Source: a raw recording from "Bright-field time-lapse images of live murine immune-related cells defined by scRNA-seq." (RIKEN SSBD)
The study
The depositors filmed single live mouse cells, then isolated each with an automated cell picker and profiled it by single-cell RNA sequencing, which gave its type. One set covers three cell lines (T cell, leukemia, hematopoietic progenitor), apparently imaged as a mixture (inferred from the file name); the other covers primary blood CD4+ T, CD8+ T and B cells.

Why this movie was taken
It is one of many recordings in a collection pairing label-free movies with sequencing-defined cell types; it was not chosen for a particular event. It shows one cell assigned to the leukemia line. Greyscale bright field, one focal plane, Nikon Ti2-E inverted microscope, 20x objective; brightness is optical contrast and depends on focus, not a reporter. 30 frames, 1 min apart, 0 to 29 min. The field is 32 x 32 µm, enlarged 4x to 400 x 400 px (0.08 µm per pixel), with fixed contrast. The crop appears re-centred on the cell in each frame, so travel across the dish cannot be read. No treatment is recorded; medium, temperature and substrate are unknown.

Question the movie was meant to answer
No specific question is stated; descriptively, what do the cell's outline, surface and internal texture look like, and do they change over 29 min?

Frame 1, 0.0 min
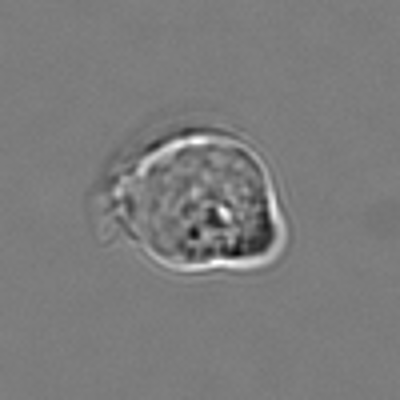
This is a single mouse leukemia-line cell, a transformed blood cell that divides in culture and probably holds its shape mainly through a thin actomyosin cortex under the plasma membrane. In such cells, cortical tension pulls the body toward a sphere. Local actin assembly pushes out protrusions, while weak points in the cortex let pressure raise blebs. Inside, a large nucleus usually leaves limited room for mitochondria, vesicles and lipid droplets. Without labels, contrast comes from refractive index and focus, so organelles can only be inferred. The recording asks how much outline, surface and interior change over half an hour in a cell whose type is known from its RNA.

At the start the cell is intact but not at rest as a sphere: it is about 14 by 11 µm and asymmetric. A smooth, blunt lobe swells from one corner, set off by a shallow indentation, and could be a broad bleb or an actin-driven protrusion. Roughly opposite, a small ragged tuft projects, perhaps ruffles, retraction fibres or a uropod-like rear. This suggests polarity, but one frame cannot show direction of movement. Compact granules, one strongly refractile, gather toward the lobed side, probably vesicles or lipid droplets, while the finely mottled remainder may contain the nucleus, whose boundary is not clear.

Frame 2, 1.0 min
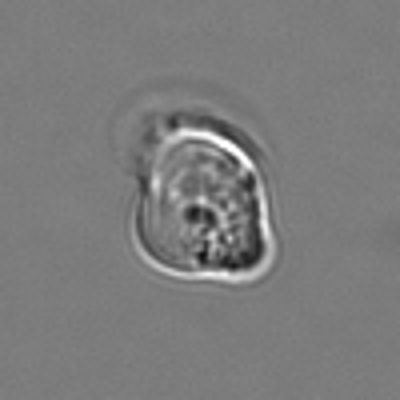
The cell has reshaped its cortex within a minute, swinging its longest dimension by roughly 35° rather than shrinking: it still measures about 14 µm by 10–11 µm and covers the same area. The ragged tuft no longer sticks out as a discrete point. In its place, blurred irregular material and a faint veil spread along the neighbouring margin. This may be a thin ruffling sheet driven by actin and lying out of focus, though part of the veil could be a focus halo. Such rapid change makes ruffles more likely than a stable uropod. The axis has turned with them, as if the front had been steered toward the new sheet.

Beside this active margin the cell has a smooth, granule-poor bulge, perhaps where nucleus or clear cytoplasm presses against the cortex. The blunt lobe persists with granules still gathered beside it, so that asymmetry outlasts the surface change and a brief bleb becomes less likely. The brightest granule has lost its glint and two dark bodies now sit centrally, through either transport or a focus change. Partial rolling of the cell could contribute to all these shifts.

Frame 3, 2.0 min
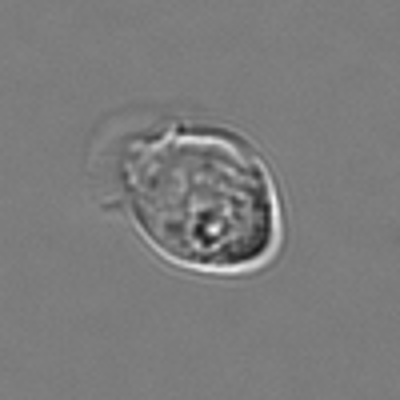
The cell swings its long axis partway back, by about 15–20°, while keeping its ruffled and granule-rich ends and staying about 14 by 11 µm. The blunt lobe has merged into a smooth, broad pole and its indentation has gone, as expected if cortical tension and internal pressure even out the contour there. The opposite end stays irregular, with folds, a short spike and a thin process reaching outward. These are probably actin-rich ruffles and microspikes, though the process could be a retraction fibre. The veil is still confined to this side, making a thin out-of-focus lamella more likely than a simple halo.

A sharp step now interrupts one flank where the strongly shaded margin behind the ruffles meets the rest of the body, perhaps a membrane fold or local cortical constriction. The smooth bulge seen beside the ruffles a minute ago has blended into the opposite flank.

The refractile body shines again, ringed by dark material, so its earlier loss of glint was probably a change of focus or tilt. The ragged tuft may likewise have been partly out of focus at 1 min. Polarity looks more persistent, but migration direction remains unknown.

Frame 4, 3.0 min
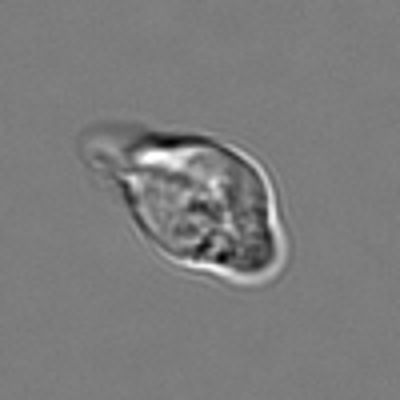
The cell is stretching and tapering, as if its cortex were contracting around the flanks while one pole bulges. The body reaches about 16 by 10 µm, and the blunt lobe stands out again with a shallow indentation on each side. Its merging at 2 min was therefore temporary. Cytoplasm is probably being squeezed into a pole with a softer cortex or active actin assembly.

At the opposite end, the folds and spikes have given way to a narrowed tip with a faint, rounded appendage reaching a few micrometres beyond it. The broad veil has drawn in around this appendage, perhaps a lamella folding up or a process lifted out of focus. This brings a uropod-like rear back into contention, with the lobe leading, but the reverse remains possible.

The flank step has smoothed out, so it was a transient fold or constriction. The refractile glint is lost again, while two dark bodies lie near the cortex at the lobe's base, consistent with organelle displacement, tilt or focus change.

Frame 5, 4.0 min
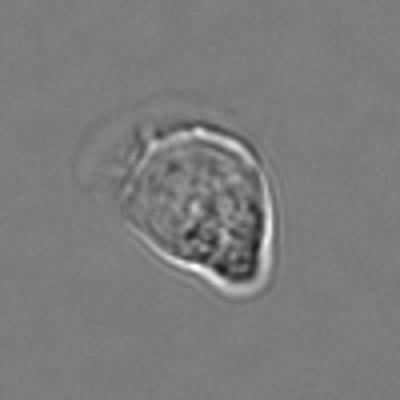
The cell has spread a broad, thin sheet from its ruffled end, most likely a lamellipodium pushed out by branched actin assembly. Where a narrowed tip and rounded appendage stood a minute ago, a faint fan now arcs around the widened pole, reaching about 3–4 µm beyond the body. Short ribs at its base could be folds or microspikes. The sheet's low contrast suggests it is very thin, and the curved outer edge favours real membrane over a halo.

The opposite lobe has narrowed into a blunt tail, still packed with granules and dark bodies, perhaps squeezed by myosin contraction. In migrating leukocytes, a lamellar front and an organelle-rich uropod behind the nucleus form this pear shape; in dendritic cells the rear organelles include lysosomes (PMC8184920). The likely front is therefore the ruffled end, opposite to the direction I favoured at 3 min, though travel remains unmeasurable.

The strong shading along one flank has gone and mottled texture fills the broad body, probably including the nucleus, so the cell may have flattened or rolled into focus.

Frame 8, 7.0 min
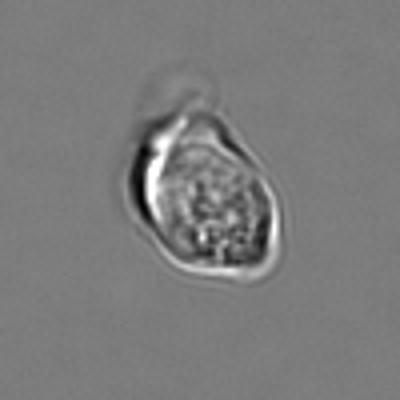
The cell keeps its front–rear axis while its front cycles through spreading, folding and narrowing. The lamella first shifts around toward the tip, still broad at 5 min. By 6 min it has crumpled into compact, refractile folds, as when actin polymerisation slows and a poorly anchored sheet ruffles backward. By 7 min only a small veil remains, about 6 µm wide, beyond a tapered tip.

The granules stay packed behind a smoother, paler compartment through 6 min, probably the nucleus, supporting the lamella–nucleus–uropod layout. A clear bulge also lifts from the flank at 6 min, perhaps a bleb or a thin side lamella, and is no longer distinct a minute later.

At 7 min the tail rounds off and granular texture reaches farther forward, perhaps because rear contraction has relaxed. Clear cytoplasm caps a curved inner boundary below the tip, possibly the nuclear edge. Strong shading now marks the flank that carried the bulge, the opposite side of the body from the one shaded at 3 min, so a steep raised edge has formed there; rolling or a change in cell height could explain part of this rearrangement.

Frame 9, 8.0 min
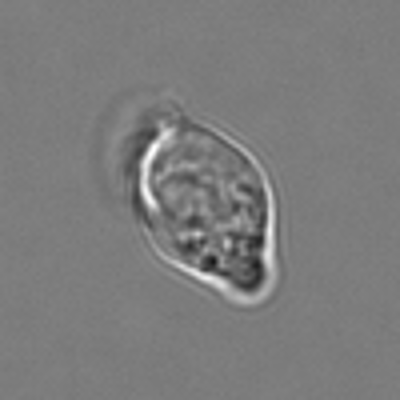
The cell squeezes its rear back into a narrow tail while spreading a new sheet at the front. The rounded end of 7 min has drawn out into a blunt knob about 3–4 µm wide, stretching the body from roughly 14 to 16 µm. Myosin contraction around the rear probably narrows it and pushes cytoplasm into the knob, so any relaxation at 7 min was brief.

The granules again crowd into this tail and its base, including one distinct dark body. The paler compartment reappears ahead of them, restoring the lamella–nucleus–uropod order. A curved contour inside it could be the nuclear edge, but the clear cap seen at 7 min is gone.

The lamella has moved from the tip around the shaded flank, forming a faint fan that reaches 3–4 µm outward, with small folds left at the tip. The flank's dark shading weakens as the fan spreads, as if bulging material had flattened into a sheet, though tilt could contribute. Actin assembly appears to shift sideways within a lasting front.

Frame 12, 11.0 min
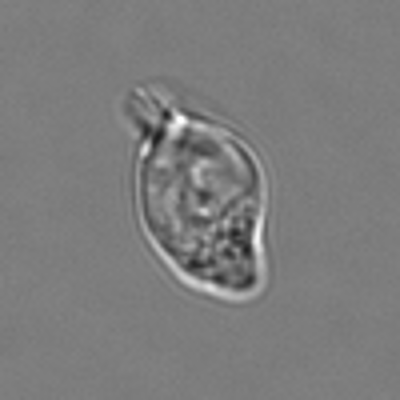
The cell gathers its broad lamella into a compact ruffle at the tip, while its front-rear axis holds. The flank fan narrows into a pointed veil by 9 min. At 10 min a strongly refractile ridge, about 9 µm long, runs from over the front of the body to 4-5 µm beyond it. This is probably the sheet folded or lifted and seen nearly edge-on, as when a weakly anchored lamella ruffles backward; a stiff actin-bundled spike is less likely, because a minute later it has opened into a shorter, ribbed tuft about 3-4 µm across. The ribs could be folds or microspikes.

The flank's dark shading strengthens again at 9 min as the fan draws in, and has mostly gone by 10–11 min. Since it is deepest when the sheet there is small, it probably marks a steep, raised edge of the body, which lowers as material spreads into the sheet or the cell tilts.

The tail pinches into a knob at 10 min, then broadens with one indented side, suggesting fluctuating rear contraction. Granules stay behind a smoother compartment, now sharply bounded with a dark central spot, plausibly nucleus and nucleolus.

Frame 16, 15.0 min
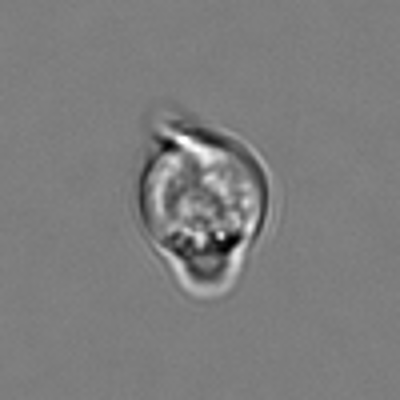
The cell turns and stretches along its front-rear axis, then abruptly pulls in, probably through cortical contraction on weak adhesion. At 12 min front and tail swing together by about 25° within a minute, so the axis pivots as a unit. The body lengthens to about 17 µm by 13 min, drops to about 13 µm within a minute and stays there. Its width remains near 10 µm and the area it covers falls by about a quarter by 15 min, so the cell has probably thickened or tilted upward. That would also explain the altered edge contrast.

At the front, the ruffle gathers into a spike at 12 min, then body cytoplasm fills a tapered extension at 13 min. A refractile spike returns at 14 min and lies obliquely across the front at 15 min, suggesting a sheet folding and unfolding rather than a stiff actin bundle.

The rear reorganises too: granules fill the tail at 12 min, but from 13 min a smooth cap appears behind them. By 15 min they crowd at the neck of a clear knob about 4 µm wide. Constriction may hold them back while cytosol enters, as in a bleb, though the knob's broad, soft rim suggests it lies out of the focal plane, which could hide granules inside. The putative nuclear outline is no longer distinct.

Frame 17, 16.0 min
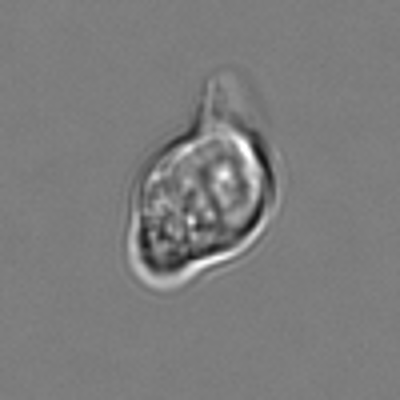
The cell turns and unfolds its front again while its rear reopens to organelles. Tail and front both swing by roughly 25–35° in the same sense as at 12 min, leaving a bend of about 20° between them. The refractile ridge that lay across the front is replaced by a thin veil reaching about 5 µm beyond the body, stiffened along one side by a straight rib. Rib and veil together support a sheet that folds and reopens, with the rib probably a folded edge or an actin bundle.

At the rear, the clear knob and its tight neck have become a broad lobe, indented on only one side and filled with granules to near its tip. Relaxed constriction probably let them flow in, as when a bleb regains its cortex and merges with the body, though tilt or refocusing could also reveal hidden granules. The granule-free rear was therefore brief.

Body length stays near 14 µm while the covered area grows by about a tenth, so the cell has begun to flatten or tip back. A smoother compartment with a curved boundary reappears toward the front, possibly part of the nucleus.

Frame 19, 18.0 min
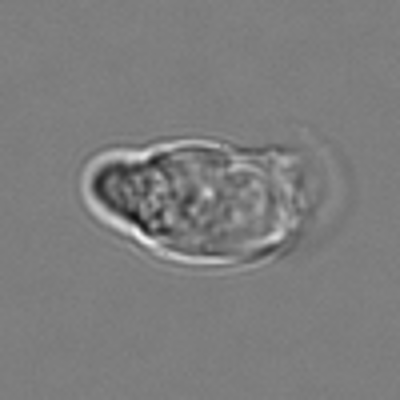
The cell turns and re-extends as a polarised unit, with a new lamella leading and the granule-packed tail behind. By 17 min the body has already lengthened from about 14 to 16 µm and the bend at the rear has straightened. Between 17 and 18 min its long axis then swings by roughly 70°, in the same sense as the smaller turns at 12 and 16 min, as it reaches about 17 µm. Because front and tail turn together, polarity has probably not been rebuilt. The rotation is toward the flank that became strongly shaded at 17 min, so actin assembly there may have steered the front, with the rear swinging into line. Passive pivoting of a weakly attached cell is also possible.

The narrow veil and rib shrink to a small cap at 17 min, then give way to a broad fan about 10 µm across and 3–4 µm deep. Folds remain at its base.

Granules concentrate in the rear third at 17 min, sharply set off from paler contents ahead. At 18 min they still fill the narrowed tail, consistent with rear contraction. A curved contour near the front could be the nuclear edge or a membrane fold.

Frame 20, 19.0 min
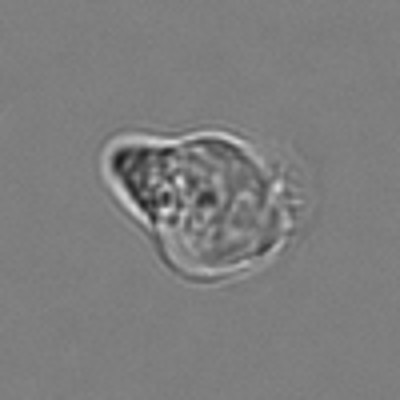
The cell draws in its lamella and shortens, while its middle swells sideways ahead of a still-contracted tail. The body goes from about 17 to 15 µm long and widens from about 10 to 11–12 µm, as expected if cortical tension pulls it toward a rounder form. The broad fan shrinks to a faint rim with short spikes and refractile folds at its base, probably actin microspikes or ribs left as the sheet folds back.

The tail tapers to a wedge that stays packed with granules. Just ahead of it, a smooth, granule-poor bulge rises abruptly from one flank. Rear contraction may be forcing cytoplasm past the neck into a softer stretch of cortex, as in a broad bleb, though a low side lamella is possible because the edge contrast reverses there, suggesting a different height.

Two dark bodies and a refractile granule stand out near the tail's base and centre, through either transport or refocusing. Polarity persists despite the front's retreat.

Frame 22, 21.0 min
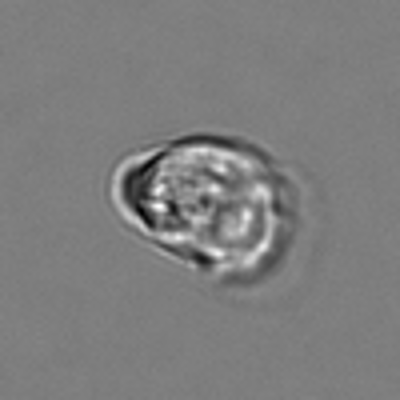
The cell extends its front as a ruffled tuft, then replaces it with a broad rim, while its rear constriction tightens and partly relaxes. At 20 min folded membrane reaches 3-4 µm beyond the body, surrounded by a faint veil. By 21 min the tuft has gone and a low-contrast crescent wraps the front and runs onto one flank, probably because actin assembly spread sideways as the folds reopened.

The flank bulge of 19 min merges into a smooth contour within a minute. As it does so, the tail pinches into a knob about 4 µm wide with most granules held at its neck, then widens into a blunt cone. The bulge was therefore brief, whether a bleb or a side lamella.

At 21 min edge contrast has reversed around the middle and front but not at the tail, so these parts probably sit at different heights, as in a tilted cell. Focus may thus explain the newly bright front contents; the rounded region there could be nucleus, vacuole or fold.

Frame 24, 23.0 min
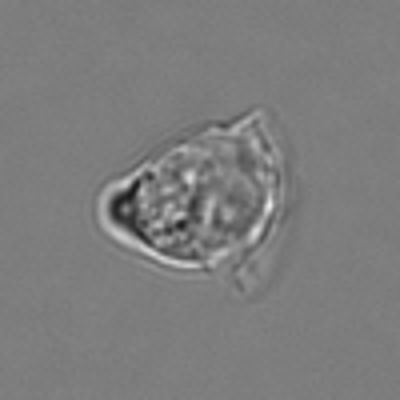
The cell broadens its front into a wedge, with membrane activity shifting from a continuous rim to the two front corners. The crescent of 21 min gives way at 22 min to a flattened front with a faint process and veil at one corner. By 23 min that corner carries a sharp point about 3 µm long, and the opposite one a thin, ribbed flap. Actin assembly probably persists at both corners while the sheet between them draws in; the point could be a folded edge, an actin bundle or a membrane strand held by adhesion.

The tail narrows again to a smooth cap holding one small granule, with the others massed ahead of it, consistent with renewed rear contraction. A rounded, paler compartment remains in front of the granules in both later frames, favouring nucleus over fold or vacuole. By 23 min the front and flank margins become thin and crisp, so the cell has probably flattened or tilted into focus, which may exaggerate its broadening.

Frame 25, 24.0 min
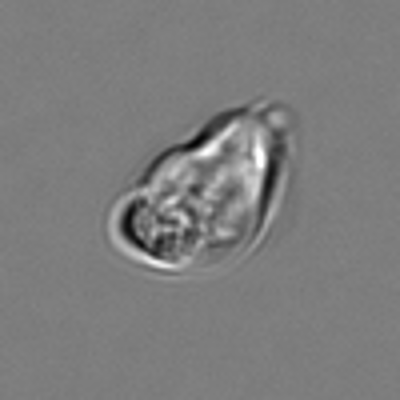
The cell resolves its two-cornered front into one tapered end, as if one corner won out over the other. The ribbed flap has gone, leaving a smooth margin. The body now points toward the other corner, where the sharp point has shortened into a small tip bearing a rounded appendage about 1–1.5 µm wide, perhaps a tiny bleb or folded membrane. The rear shifts in the same sense, so the whole axis turns by roughly 20–30° toward the winning corner, opposite to the large turn at 18 min. The body lengthens from about 15 to 16–17 µm and narrows, so contraction around the flanks probably pushes cytoplasm forward. Two shallow indentations along one flank fit this.

A thin, granule-free crescent persists on the opposite flank below the lost flap, either residual lamella or clear cytoplasm.

The tail's smooth cap opens into a broad, rounded lobe, and granules move almost to its end, as at 16 min. Relaxed rear constriction probably readmits them. Thick, strongly shaded edges return around the front, so the cell has probably also grown taller there or tilted, which supports part of 23 min's broadening being flattening. The putative nuclear outline is again unclear.

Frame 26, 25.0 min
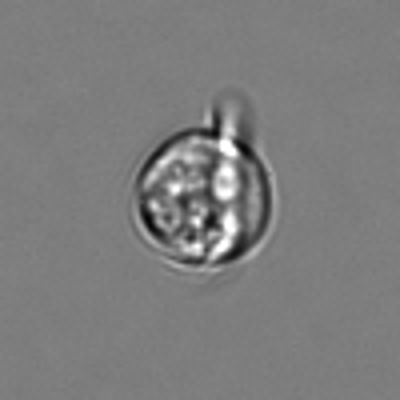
The cell abruptly loses its elongated pear shape and rounds up, probably because cortical tension pulls it in as weak attachments let go. The body shortens from about 16–17 µm to a nearly circular 11 µm, and the tail lobe and flank indentations vanish. Its smaller outline, with a thick, even margin, suggests that it has grown taller; tipping upright, so that we look along its long axis, could give the same outline. One frame cannot show whether this is a pause, detachment, stress or mitotic rounding.

Surface asymmetry survives as a single blurred process about 3 µm long, with a strongly refractile base. It is probably folded front membrane lying out of focus, though a retraction strand is possible.

Granules and bright bodies now occupy most of the body rather than the rear, through mixing or overlap in the new view. A clear crescent remains along one flank, perhaps continuous with the granule-free strip seen a minute ago; its sharp inner boundary could be a fold or a compartment edge. No nucleus or chromosomes can be identified.

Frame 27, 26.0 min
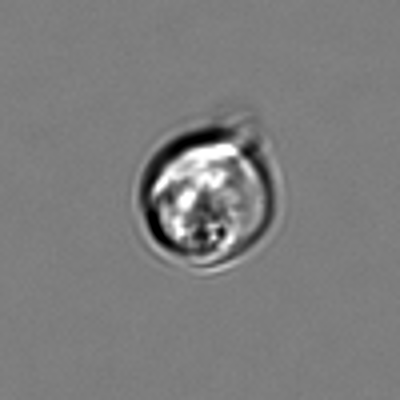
The cell stays rounded for a second minute, holding at about 11 µm across, while it takes in most of its remaining protrusion. The process shrinks from about 3 µm to a faint, folded stub of 1.5-2 µm and sits slightly farther around the margin. Cortical tension is probably still dominant, reabsorbing front membrane faster than new actin assembly extends it, although part of the process could simply have tilted out of focus.

Two dark bodies now lie close together near the cortex roughly opposite the stub. This recalls the earlier granule-rich rear and weakly favours true rounding with a residual front-rear axis over tipping fully upright.

The granule-free crescent persists as a broader pale zone, but its sharp inner boundary and the bright bodies along it are gone, so that boundary was more likely a transient fold or optical edge than a lasting compartment. The heavier shading around one side suggests a tall or tilted cell. Without visible chromosomes, mitotic rounding remains untested.

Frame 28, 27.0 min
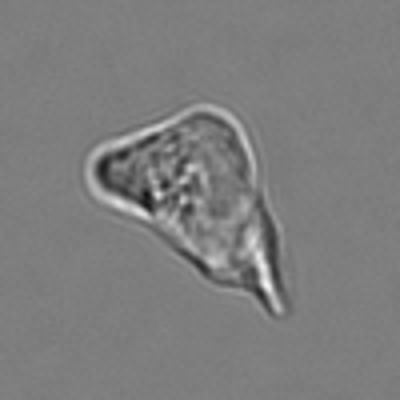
The cell breaks out of its rounded state within a minute, re-extending to about 16 µm (roughly 19 µm with its front process), and the area it covers grows by about a third. Cortical tension probably no longer dominates all round, and renewed flank contraction with actin assembly restores a polarised, wedge-like shape. This makes 25–26 min a brief collapse, or an end-on view, and argues against mitotic rounding or lasting detachment.

A stiff-looking refractile ridge runs over the front and 3–4 µm beyond it, resembling the folded sheet of 10 min, though an actin bundle remains possible. The blunt rear lobe, about 5 µm wide, holds few distinct granules; most mass ahead of it, behind a smoother compartment that is plausibly nucleus.

Since 26 min the protrusion and granule-rich side have both turned by roughly 90–110° in the same sense, as if the cell had pivoted. Compared with its last pear shape at 24 min, however, the front has swung by about 95° and the rear by only about 40°, so the two ends now meet at a bend. A new front formed beside a lasting rear fits as well as a rigid pivot. The thin, bright rim and weaker interior contrast suggest a flatter cell or a shifted focal height.

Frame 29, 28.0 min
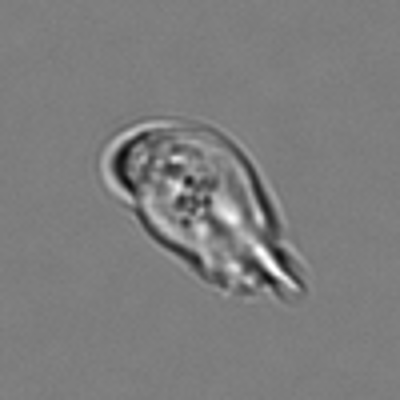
The cell keeps its polarised form but smooths from an angular wedge into a compact pear, while its front membrane refolds. The body stays near 16 µm long, but the bulging shoulder flattens and the narrow rear lobe widens into a rounded cap. Rear constriction has probably eased, letting cortical tension even out the contour and cytoplasm flow back; a slight roll could contribute.

The refractile ridge persists but swings about 25–30° toward the cell's long axis. A faint veil now lies beside it, and ragged folds line the rest of the front. This favours a folded lamella over an isolated stiff spike, although actin bundles could still support the fold.

Several small dark bodies now cluster mid-cell, with mottled material behind them in the rear. Vesicles or lipid droplets may have moved, but refocusing is equally possible, since the flank edges have turned dark while the rear rim stays bright, suggesting a tilt. The putative nucleus is no longer distinct.

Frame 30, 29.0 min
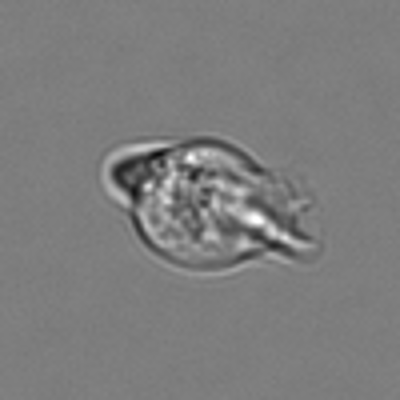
The cell tightens its rear again as its middle swells, and it opens a new sheet beside the front fold. The body shortens by 1–2 µm and widens to about 10 µm, while the rounded rear cap narrows to a blunt cone behind an indented neck. Myosin contraction there is probably pushing cytoplasm forward. Most granules lie ahead of the neck, though the cone's dark shading could hide some.

The refractile ridge turns with the body by roughly 15–20° and bends slightly. A faint veil with short spikes now spreads on one side of it, while the ragged folds on the other side have smoothed away. This strengthens the reading of the ridge as the folded edge of a lamella, perhaps stiffened by actin bundles.

The mid-cell dark bodies blur into coarse mottling, through dispersal or refocusing, and no nuclear outline is clear. The recording ends with the cell still polarised: outline and surface change every few minutes, but the ruffling front and granule-rich rear largely endure or return. True migration remains untested.

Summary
This leukemia-line cell behaves as a small polarised unit whose shape probably reflects a contest between contractile actomyosin cortex and actin-driven sheets. A ruffling end was present from 0 min. By 4 min it had spread a thin lamella opposite a granule-packed tail, with a smoother compartment, plausibly the nucleus, between them in many frames. The front then repeatedly spread, folded and reopened (fans at 4, 8 and 18 min; refractile ridges at 10, 15 and 27–29 min). The rear narrowed and widened, and its granules appeared to withdraw and return (15–16 and 23–24 min).

The axis kept turning. It held steady from 5 to 11 min, then swung in steps in one sense (about 25° at 12 min, 30° at 16 min, 70° at 18 min and 20° at 19 min), and came back by about 60° by 24 min. At 25–26 min the cell rounded to about 11 µm, then re-extended by 27 min with its axis turned again, so mitotic rounding is unlikely. It ended polarised at 29 min. Pear shape, lamella and tail resemble those of crawling leukocytes, but travel could not be read, and the molecular causes are inferred.

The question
Partly answered. The outline changes clearly, from asymmetric (0 min) through pear-shaped or elongated (7, 18, 24 min) and nearly circular (25–26 min) to a wedge and back to pear-shaped (27–29 min), with body length ranging from about 11 to 17 µm. The area it covers falls by about a quarter from 13 to 15 min, is smallest at 26 min and grows by about a third by 27 min, so height or tilt must change too. The surface also changes clearly: one end carries veils, folds, spikes or a ridge, while the tail is mostly smooth (18, 29 min).

The interior is answered less well. It is coarsely granular, usually densest toward the rear (18, 24 min), with a paler region ahead, but tilt and focus can mimic granule movement, and organelle identities are unproven. One cell cannot show whether these features typify the leukemia line: among three others filmed the same way, one kept a rear knob opposite a ruffling front, one kept a knob with ruffles elsewhere on its surface, and one stayed mostly round with brief protrusions.

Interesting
1. The front-rear axis may outlast turning and rounding. Front and tail turned together at 12, 16 and 18 min, suggesting a stored polarity that is steered rather than rebuilt, as polarised neutrophils often make U-turns and a strong, myosin-rich rear resists reorientation (PMC8595366). Confidence is moderate for these turns. It is low for 26–27 min, because against 24 min the front moved far more than the rear and the cell could have tipped upright; another cell of this line did keep its rear knob through a similar two-minute rounding. Fast 3D imaging of F-actin and a centrosome or uropod marker would test this.

2. The rear neck may act as a valve for organelles. Granules lay ahead of a clear knob at 15 min and filled the lobe a minute later. Pulsed myosin contraction or bleb repair could explain this; confidence is low, because the knob's soft, broad rim suggests it was out of focus. In dendritic cells, rear lysosomes promote myosin II contraction (PMC8184920), so the granules could also influence the neck. Label myosin II and lysosomes or lipid droplets in 3D, then inhibit ROCK or myosin.

3. The front sheet may fold because it adheres poorly. A ridge became a ribbed tuft at 10–11 min and bordered a veil at 28–29 min. Fish keratocytes on weakly adhesive surfaces are likewise small and round with variable protrusion and retraction (PMC3086868). Confidence is moderate for folding, low for adhesion as the cause. Compare integrin-ligand and non-adhesive surfaces, using membrane label and interference reflection imaging.

